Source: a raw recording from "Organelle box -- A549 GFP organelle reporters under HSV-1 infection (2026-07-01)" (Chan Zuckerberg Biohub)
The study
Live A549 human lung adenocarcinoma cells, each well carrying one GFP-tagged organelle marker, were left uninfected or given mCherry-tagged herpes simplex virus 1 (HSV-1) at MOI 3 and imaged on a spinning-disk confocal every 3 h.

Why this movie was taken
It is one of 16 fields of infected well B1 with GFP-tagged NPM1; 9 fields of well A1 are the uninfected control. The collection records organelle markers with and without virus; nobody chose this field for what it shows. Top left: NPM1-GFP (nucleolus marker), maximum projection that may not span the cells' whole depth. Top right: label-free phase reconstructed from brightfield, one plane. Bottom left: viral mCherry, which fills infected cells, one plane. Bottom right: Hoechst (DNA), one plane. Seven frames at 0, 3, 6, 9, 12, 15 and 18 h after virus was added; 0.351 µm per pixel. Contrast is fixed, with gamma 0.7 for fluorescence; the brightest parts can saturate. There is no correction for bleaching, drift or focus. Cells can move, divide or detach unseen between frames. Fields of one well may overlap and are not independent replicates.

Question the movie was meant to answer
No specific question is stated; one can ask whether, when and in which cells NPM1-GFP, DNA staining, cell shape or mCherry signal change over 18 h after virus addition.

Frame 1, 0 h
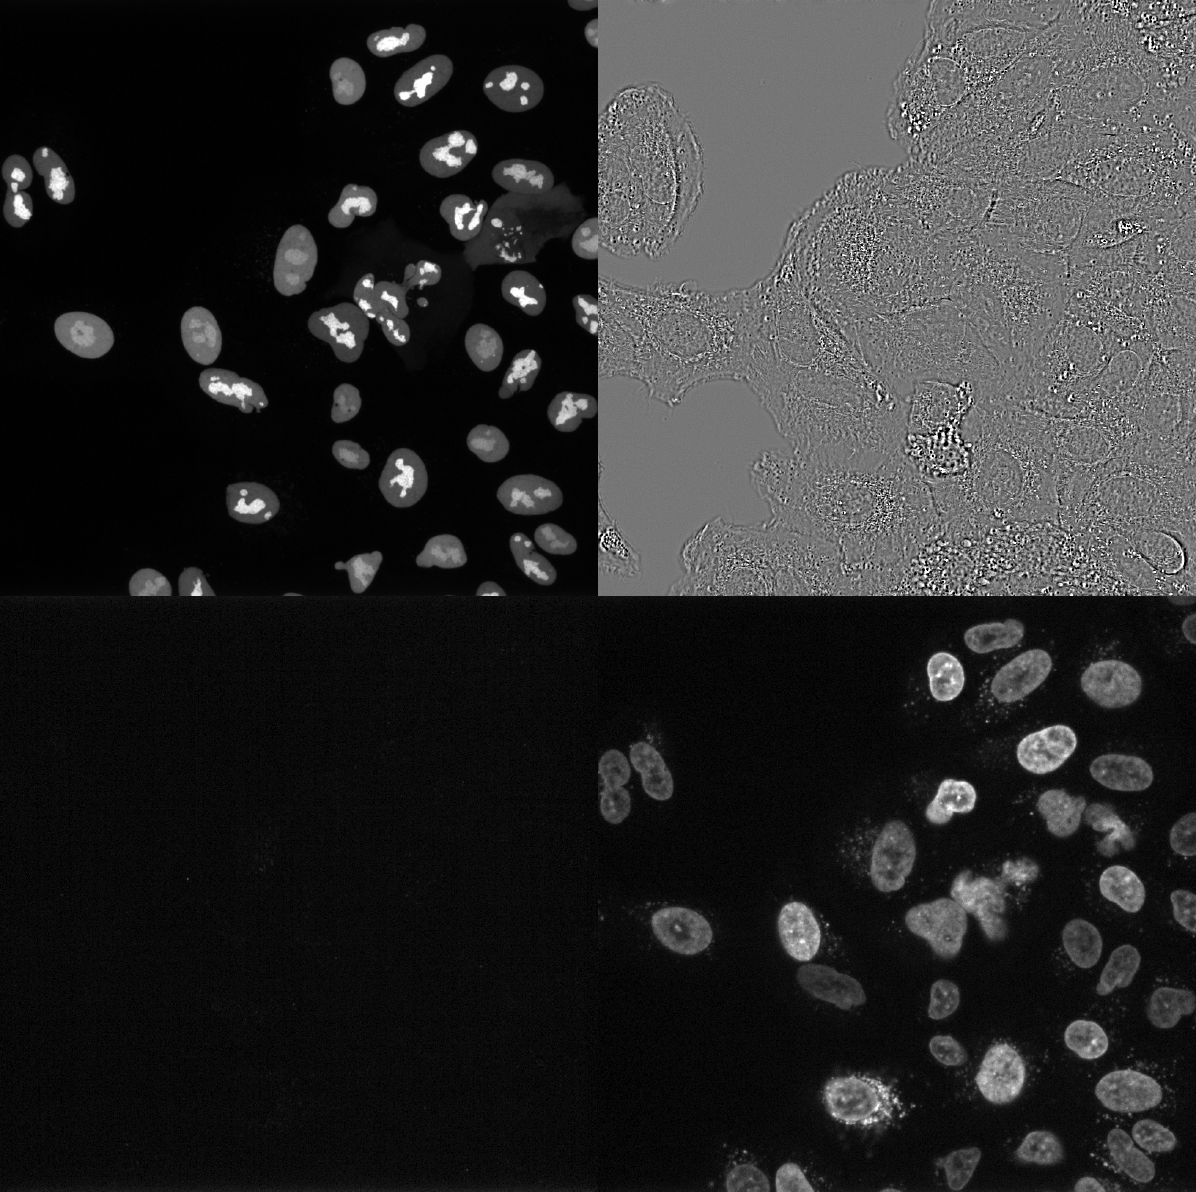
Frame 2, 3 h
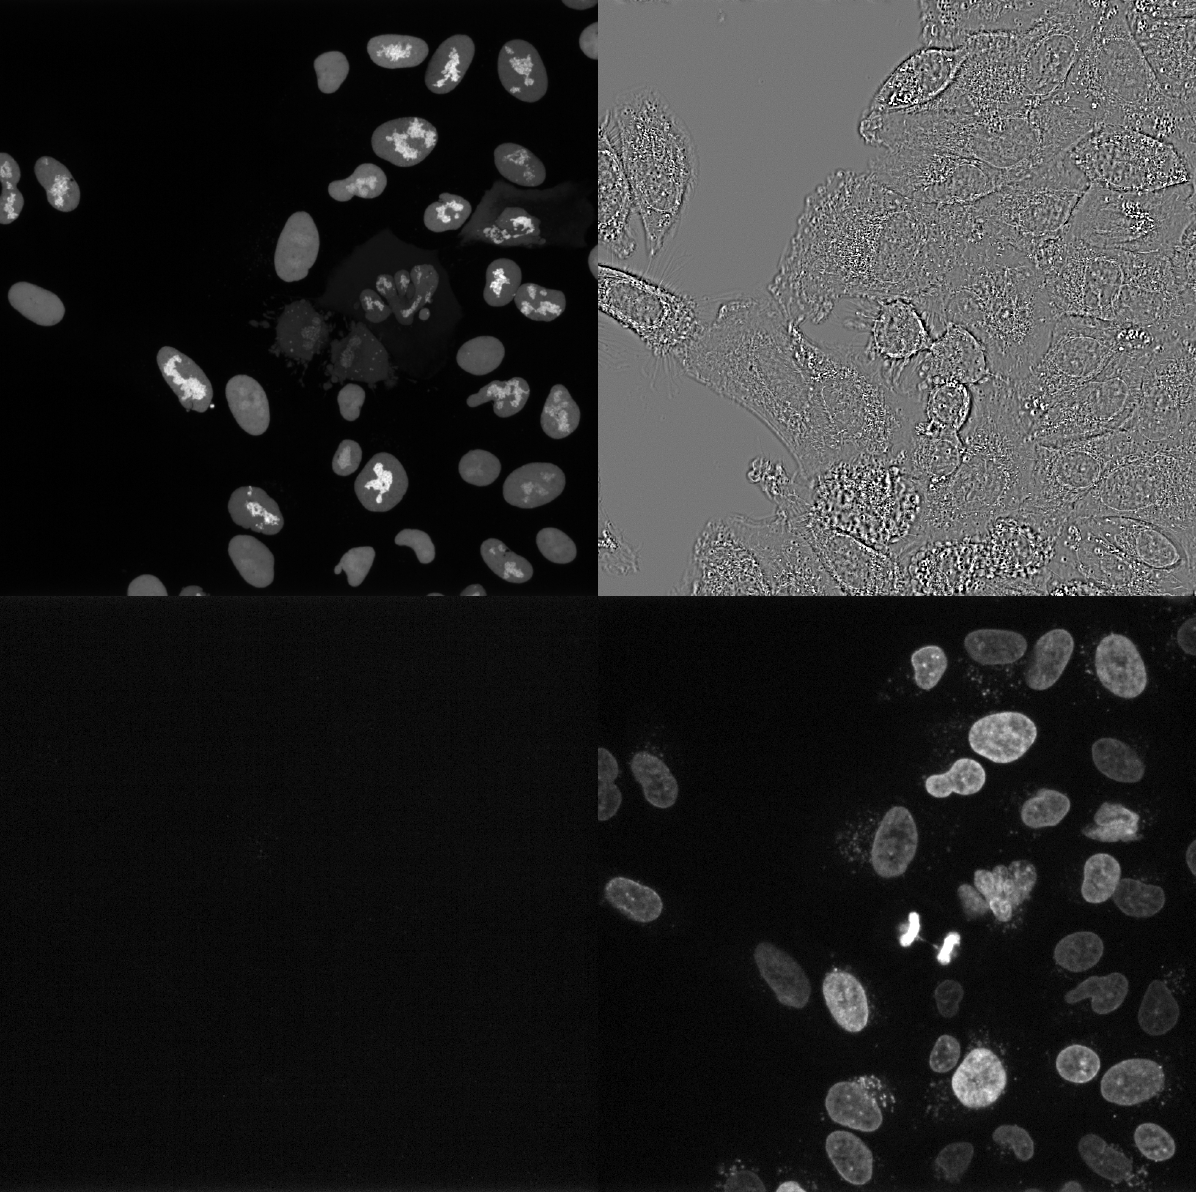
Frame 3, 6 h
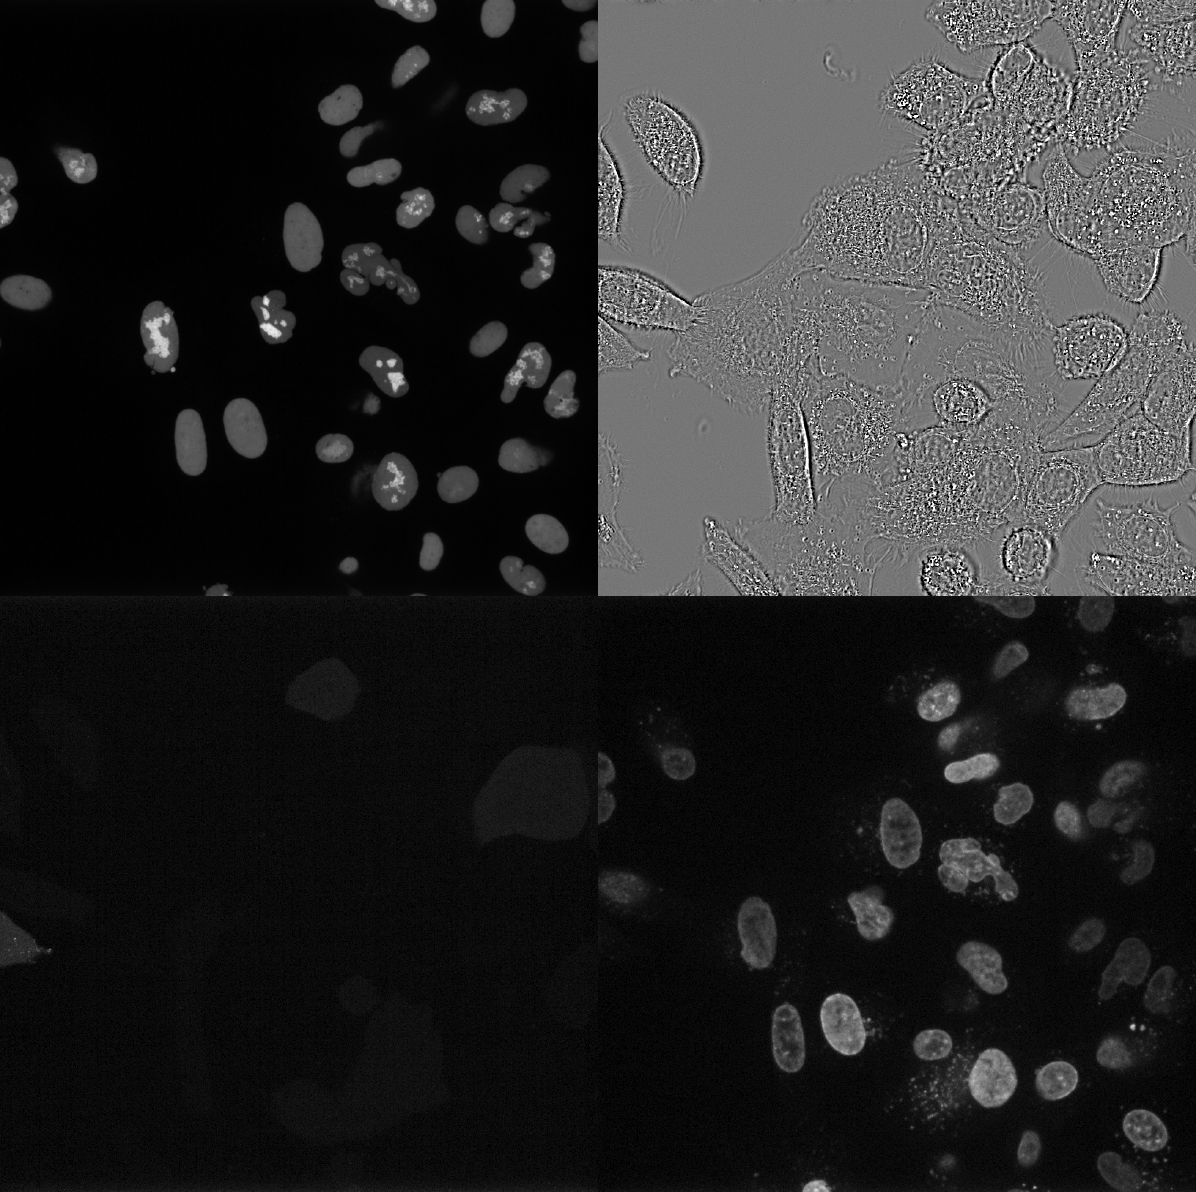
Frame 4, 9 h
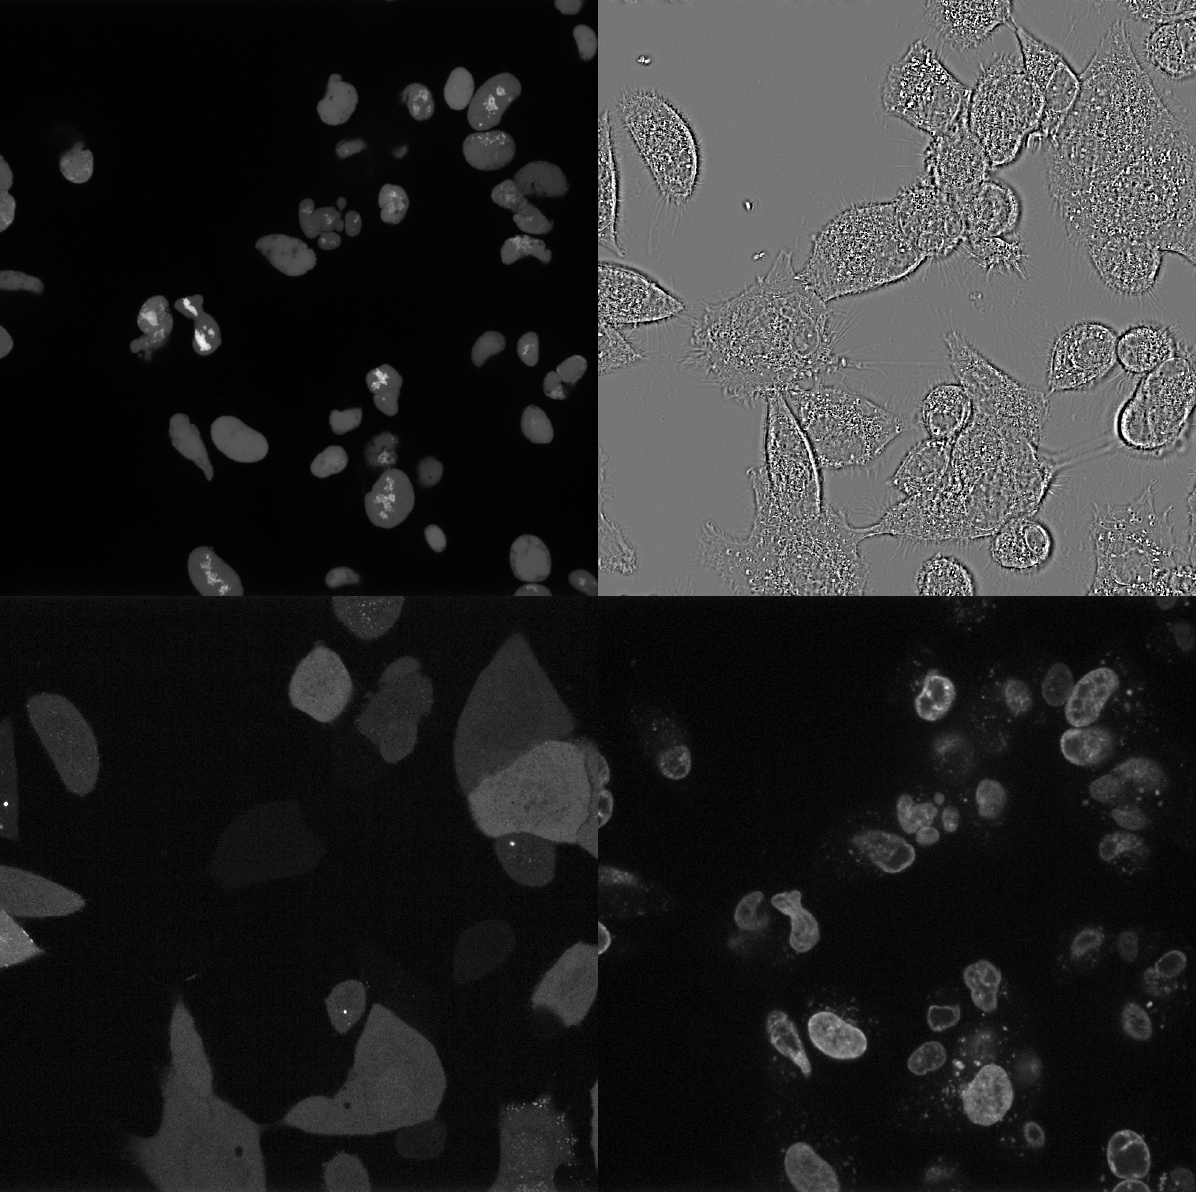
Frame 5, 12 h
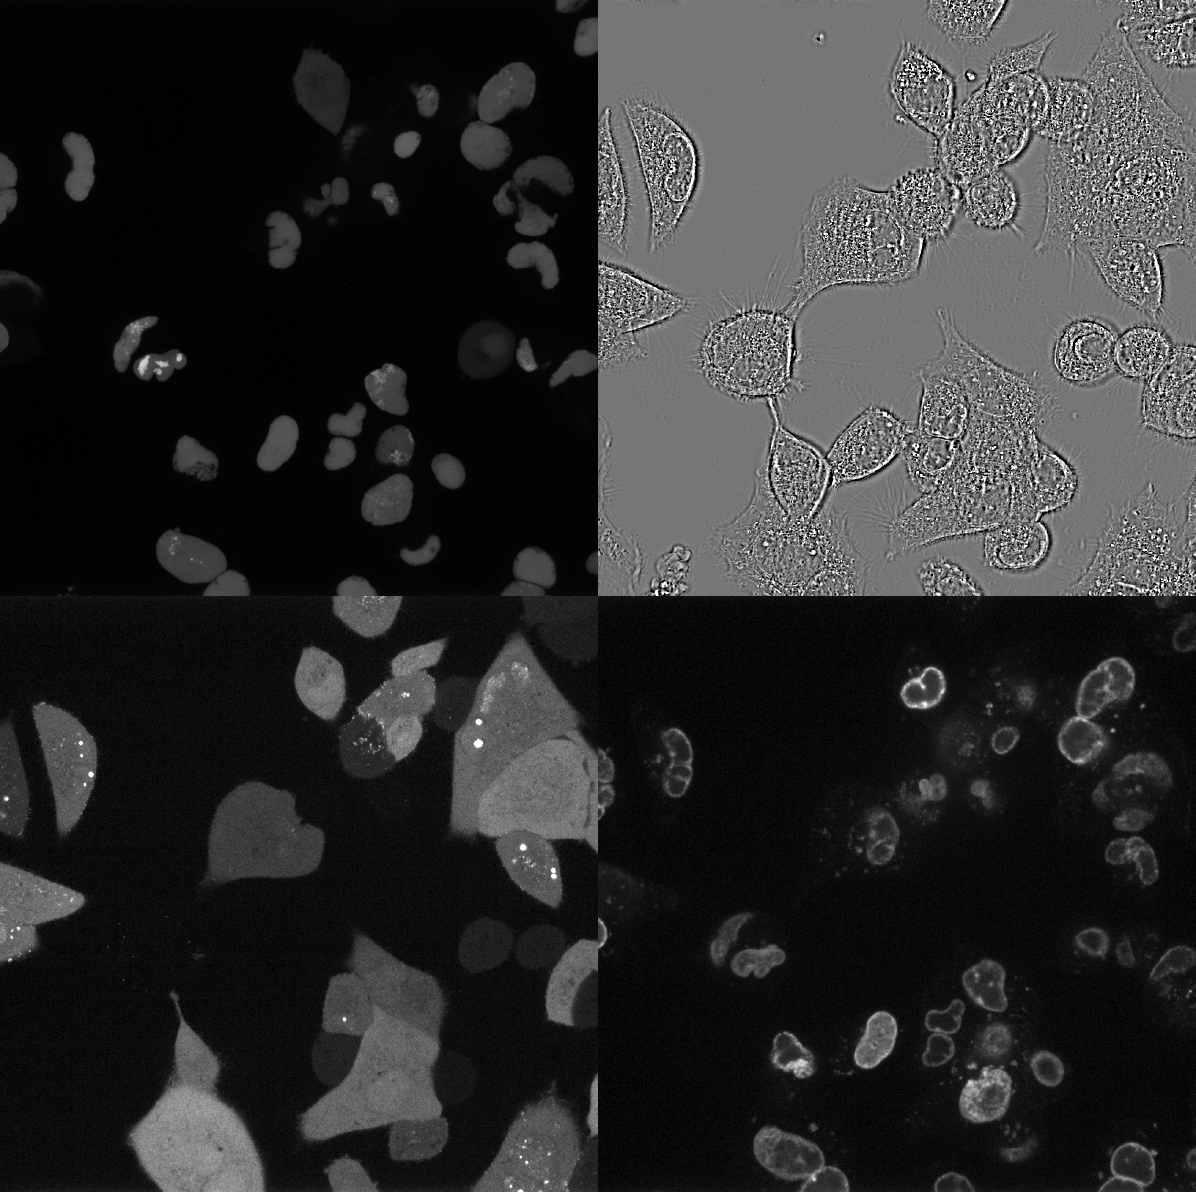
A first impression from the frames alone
The two cells with abnormal nuclei at the start give rise to some of the latest responders. Seen: both cells have irregular DNA and cytoplasmic NPM1-GFP at 0 h. The probable descendants of the one dividing at 3 h carry dense nucleoli at 6 to 9 h, while many other nuclei have lost theirs; they lose them as mCherry appears, by 12 h in one and 15 h in the other. The multilobed cell becomes only faintly positive by 15 h. Inference: mitosis or a ruptured, fragmented nucleus may delay productive genome delivery, or cytosolic DNA sensing may restrain the virus. Passing through mitosis may also reset nucleoli after the early dispersal wave. Two related-looking cells may be coincidence.

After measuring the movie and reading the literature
Oddly shaped nuclei do not reliably delay herpes
In this film, one cell with a many-lobed nucleus and the probable daughters of a dividing cell lit up with virus rather late, but 3 of 8 such cells followed in three films of one well lit up early or at the usual time and some smooth-nucleus cells were just as late, so no link is shown, and a modest delay can be neither shown nor excluded.

No link between lobed or dividing nuclei and late infection is shown. Of 8 such units followed by eye in three fields of one well, 3 were mCherry-positive by 9 h, against 29 of 46 tracked nuclei (p=0.25). Tests that would settle the idea cannot be run here: divisions before 0 h, rupture or DNA-sensing markers, viral dose and a second well are missing.

What is seen: two touching A549 nuclei at 0 h, one trilobed and one multilobed. At 3 h a telophase pair occupies the trilobed cell's position, so it is probably the mother. Its probable daughters are rich in compact NPM1 at 6 h (contrast 6.0 and 5.4, field median 1.85) and lose it as mCherry appears, at 15 h and 12 h. The multilobed cell is faintly red by 15 h, but its nucleoli had dispersed by 12 h. Only the multilobed cell, not both, had clear cytoplasmic NPM1-GFP.

Daughter B is one frame late. Daughter A shares an outline from 12 h with the nucleus of a smooth, equally late neighbour, by fusion or overlap. All 6 latest tracked nuclei had smooth shapes at 0 h, and solidity does not predict mCherry at 12 h (rho 0.016, n=46).

Evidence against my reading: two of the three early units, the fragmented cell in this field and the B1 telophase pair, also share outlines with other nuclei. The B14 binucleate cell is the one clean on-time case. Among 4 clean units only 1 was positive by 9 h (p=0.29), and tracking lost the most lobed nuclei. Two smooth late nuclei in B9 could have divided before filming. A modest delay is therefore possible. The other movies alone give 2 of 4 on time (p=0.63).

The GFP projection can stack neighbouring cells, mCherry is one plane and frames are 3 h apart, so apparent lineage, shared outlines and weak onset can be wrong.

Untested: mechanism. Cytoplasmic NPM1 with lobed nuclei is best read as recent mitotic exit, because uninfected controls show similar signal around paired nuclei; this is inference. Nucleolar loss itself goes with infection, since controls retain contrast for 18 h, and B23/NPM1 redistribution by HSV-1 is published.

The nearest paper opened, PMC5676043, already shows that expression is less likely near mitosis and stalls in most cells dividing after onset, while early post-mitotic cells are permissive. A study including A549 reports independence from cell cycle. The record reports nothing on this. What is left as new is an unproven idea about multilobed cells. Most likely this is coincidence.

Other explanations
1. Mitosis near inoculation delays or weakens viral expression, about 25%. For: daughters at 12 and 15 h; 1 of 4 clean units on time; published cell-division effect. Against: 3 of 8 units by 9 h; that paper finds cells infected soon after mitosis the most permissive; a study including A549 heads its section 'HSV-1 heterogeneity is independent of cell cycle and size'. Division before 0 h is untested.
2. Mitosis resets nucleoli, about 30% as a contributor to nucleolar contrast only. For: contrast 5.4-6.0 in 2 of 2 probable daughters at 6 h, field median 1.85. Against: presumed mother already 6.05 at 0 h; the smooth neighbour kept nucleoli to 9 h; contrast at 0 h does not predict mCherry.
3. Nuclear rupture or cGAS/IFI16 sensing, about 3%; untested, no marker imaged.
4. Fewer incoming genomes in rounded or crowded cells, about 15%; untested, overlaps coincidence.
5. Focus or single-plane artefact, about 5% for the multilobed cell: its whole outline is dark beside a bright neighbour in the same plane at 15-18 h.
Contributors overlap, so numbers need not sum to 100.

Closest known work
NEAREST: PMC5676043 (opened; Drayman 2017), live single-cell HSV-1 reporter imaging. Same: onset varies between cells and depends on cell cycle; expression probability falls toward the next mitosis (about 0.5 to 0.32, or 0.18 when observed directly); 70% of cells dividing after reporter onset have a lower slope, near zero. Different: no lobed nuclei, no NPM1; division comes after reporter onset, whereas here it comes before; cells infected soon after mitosis are permissive.
LEFT AS NEW: only the unproven idea that multilobed post-mitotic cells start late, and the bright nucleoli in 2 probable daughters. Neither is established.
PMC5750403 (opened by passages): commentary stating the same.
PMC10374626 (opened by passages): fixed HeLa, A549 and BJ; reports independence from cell cycle and size; mitotic cells excluded, so does not test division.
PMC3019417 (opened): HSV-1 UL24 redistributes B23/NPM1; no lineage or nuclear shape.
PMC5671993 (abstract only): onset can differ by more than 3 h between cells.
No paper on lobed or multinucleate nuclei and late HSV-1 onset appeared in the searches; few searches, so weak evidence of absence.

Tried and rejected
- Automatic lineage linking: 46 of 121 nuclei reached 12 h; the most lobed were lost, so units were followed by eye. Chosen by eye and not blind.
- Auto statistic for cytoplasmic GFP: no such cell survived to 12 h, so no test.
- Hoechst-bright objects as mitosis detector: found the 3 h and B1 pairs but also bright interphase nuclei; not used for counts.
- Bleaching or imaging damage as the cause of nucleolar loss: rejected, controls keep contrast 3.3-4.75, infected fall to about 1.2.
- Initial nucleolar contrast as predictor of mCherry: none (rho 0.077 at 12 h, 0.099 at 9 h).
- Onset comparisons: all 8 units Mann-Whitney p=0.33; 4 clean p=0.18; other movies only p=0.68. None significant; power is low.
- Data handling: the GFP maximum projection can stack nuclei of two cells, and can produce apparent lobing or shared outlines; mCherry and Hoechst are one plane, so an out-of-focus part can look dim. Gamma was undone, but 8-bit rounding makes weak onsets (20-35) uncertain by a frame. Three-hour frames can swap identities. These could create the claimed lineage or shift onset; they cannot easily explain the dark multilobed cell beside its bright neighbour.

